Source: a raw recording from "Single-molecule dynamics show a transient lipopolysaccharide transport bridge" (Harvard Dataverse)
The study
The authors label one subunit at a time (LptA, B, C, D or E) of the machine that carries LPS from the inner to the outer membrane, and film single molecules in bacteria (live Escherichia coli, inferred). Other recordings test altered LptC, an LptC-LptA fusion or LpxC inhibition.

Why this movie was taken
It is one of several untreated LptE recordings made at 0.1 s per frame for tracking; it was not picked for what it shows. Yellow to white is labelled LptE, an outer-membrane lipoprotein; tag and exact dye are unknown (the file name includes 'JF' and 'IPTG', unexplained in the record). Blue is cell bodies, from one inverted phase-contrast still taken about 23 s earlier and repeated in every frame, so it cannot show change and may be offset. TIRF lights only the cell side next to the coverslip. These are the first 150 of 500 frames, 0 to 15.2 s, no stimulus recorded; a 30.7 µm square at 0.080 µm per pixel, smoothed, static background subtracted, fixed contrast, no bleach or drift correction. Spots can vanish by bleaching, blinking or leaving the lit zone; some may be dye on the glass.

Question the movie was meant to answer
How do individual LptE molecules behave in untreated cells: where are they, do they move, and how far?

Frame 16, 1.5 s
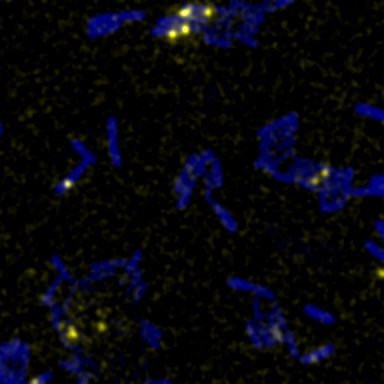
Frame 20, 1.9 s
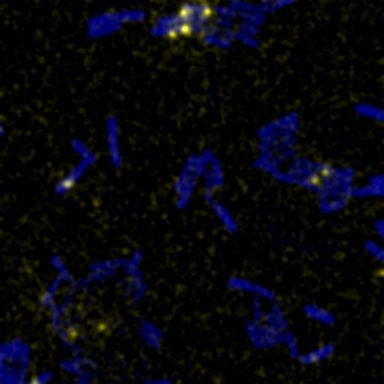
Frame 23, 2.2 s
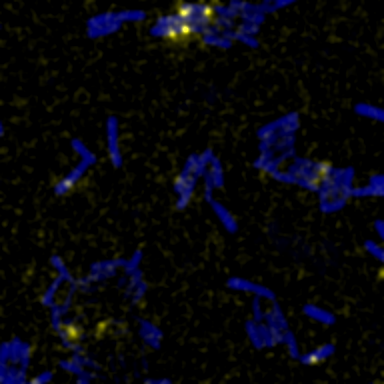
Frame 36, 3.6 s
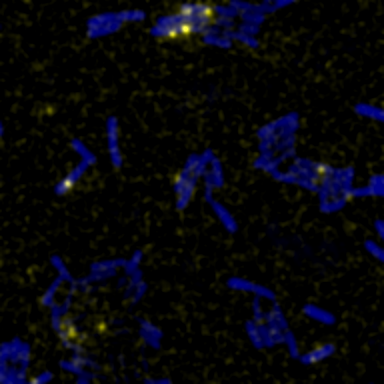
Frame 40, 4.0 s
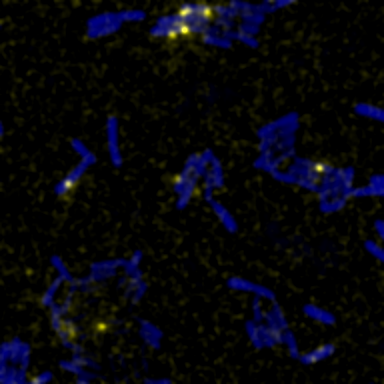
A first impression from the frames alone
One LptE spot travels about 0.8 µm in one general direction, with a pause, while its neighbour stays fixed. Seen: a compact spot lights at about 1.3 s, creeps one way to about 0.65 µm by 4.3 s, pauses until about 5.2 s, moves on to about 0.8-0.9 µm, then goes dark within about two frames. The neighbouring site, the single rod's spot and the raft's foci do not shift. Established: outer-membrane barrels are usually confined, and LptE normally plugs LptD. Inference: this may be LptE not seated in LptD, for example if the 'IPTG' in the file name means LptE is made in excess. It may also be a translocon that can slide. The average pace, roughly 0.2 µm/s, is slow for an inner-membrane protein but quicker than wall-synthesis complexes are usually reported to move, so riding on that machinery is unlikely. One path cannot separate directed motion from slow diffusion. The still phase image also cannot exclude one loosely attached cell sliding while its neighbour, perhaps in another cell, stays put.

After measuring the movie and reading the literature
One LptE spot wanders while its neighbours stay
In one movie, one of 22 long-lived spots of the lipopolysaccharide-transport lipoprotein LptE shifted about 0.8 µm in four seconds between spots that stayed put; the path fits slow random wandering, and why this spot moved is untested.

LptE plugs the LptD barrel, so labelled LptE should mostly stand still. It does: in this movie 21 of 22 long tracks stay within 0.5 µm of their start, against 21 of 39 for inner-membrane LptC measured the same way. The one exception is the spot the first reader picked. What could not be tested comes first: there is no simultaneous image of the cells and no LptD label, and my attempt to register the dim cell bodies failed its positive control. Why the spot moved is therefore unknown.

That it moved is well supported. Two-spot fitting gives a continuous path of 0.79 µm net between 1.3 and 5.7 s, slow between about 4 and 5.2 s, then loss within two frames. A faint spot was already there at the start, and the neighbour dims at 2.2 s. The neighbour and a second weak emitter on the other side of the path stay fixed. Bright references elsewhere move no more than 0.35 pixel; blended or crowded spots shift more, but not as the mover does. Up to five fixed blinking sites fit worse than one moving spot. Smoothing and cropping cannot create this movement, though the choice of region and track makes it unrepresentative.

Direction is not shown. A random walk with D = 0.015 µm²/s gives such a path in 6-7% of cases. A drift term reaches p = 0.02, about 0.36 after allowing for picking one of 22 tracks.

The nearest known result is outer-membrane lipoprotein tracking in E. coli: 0.021 µm²/s without a wall anchor, 0.004 with one (PMC7066135). The rate here fits the unanchored case, but the barrel CirA moves at 0.018 too, inside a 0.54 µm domain (PMC13043748), so rate does not decide between free LptE and a sliding translocon. Only the length of travel leans towards something unconfined. One loosely held rod shifting also remains possible, because spots cannot be assigned to rods and the fixed ones may be dye on the glass.

It did not repeat cleanly: tracker candidates in two of three sister LptE movies and in LptD lie where blinking can mimic motion. So the count is one clean event in four LptE movies.

The source paper could not be opened; it probably plots LptE mobility. I judge this a real but probably ordinary excursion of a slowly diffusing outer-membrane molecule. Decisive checks: all 500 frames of every LptE recording, LptE and LptD in two colours, LptE level varied, and phase filmed alongside.

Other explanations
(a) LptDE translocon that slid beyond its usual domain: about 15%. For: barrel-like D. Against: travel beyond usual confinement; no clean LptD mover, but only 15 long LptD tracks in one movie. 
(b) One rod sliding or rolling: about 13%. For: only one still exists, 23 s earlier, and the unmasked body registration gave 1-2 px offsets in f1-42 in the mover's direction. Against: that method failed its positive control; fixed emitters lie on both sides of the path and the rods are packed. But spots cannot be assigned to rods, and fixed ones may be dye on the glass. 
(c) Free dye or labelled debris on or near the cell: about 8%. Against: the path lies on a rod in the phase still. 
(d) Successive blinking of fixed emitters: about 5%. Against: even five sites fit worse than one mover and amplitude is fairly steady, 152 ± 31. The threefold brightening at about f15 could be a second emitter at the starting point. 
(e) Directed transport: about 4%. For: convex MSD and drift p = 0.02 uncorrected. Against: p about 0.36 after selection. 
(f) Other or unknown: about 5%.

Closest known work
Nearest: PMC7066135 (opened): E. coli outer-membrane lipoprotein tracking, Pal 0.004 and lipoylated PAmCherry without the wall-binding domain 0.021 µm²/s. Same: slow diffusion of an untethered outer-membrane lipoprotein. Differs: not LptE; short (about 0.4 s) tracks. 
PMC13043748 (opened): CirA and LPS confined to about 0.54 µm, D about 0.018. Same D; differs in that this spot goes about 0.8 µm. 
PMC5147803 (opened): FepA confined to a 0.18 µm radius. 
PMC5852019 (opened): outer-membrane proteins restricted in islands; context. 
PMC12644819 (opened): LptDEMY structure; no mobility data found by the words searched. 
PMC12498426 and PMC13742822 (opened): nothing on LptE mobility in the passages found. 
PMC10842706 (source): could not be opened. 
Left as new: only that a single LptE spot was seen to make such an excursion, n = 1.

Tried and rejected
Rejected: field drift as the cause (with blended spots that shift reported above) and crossfade among up to five fixed sites. No repeated frames: every frame-to-frame difference is 5.3-6.9 grey levels. 
Not established: directed motion (selection-corrected p about 0.36). 
Inconclusive: cell sliding. Body registration gave 1-2 px early offsets; repeated with spots masked, it did not recover a planted shift in any of four regions, so it is discarded. 
Not accepted: candidates in LptE 004, 007 and LptD. 
Nine literature searches gave no open paper on LptE mobility in live cells. 
Projection, averaging, excerpting: single-plane frames, no projection. Smoothing, 2x enlargement and one static background cannot make a spot travel, but they blur close emitters together. The 'spot-rich' crop and choosing one track make it unrepresentative, so no mobile fraction can be taken from it; frames 151-500 were not available.

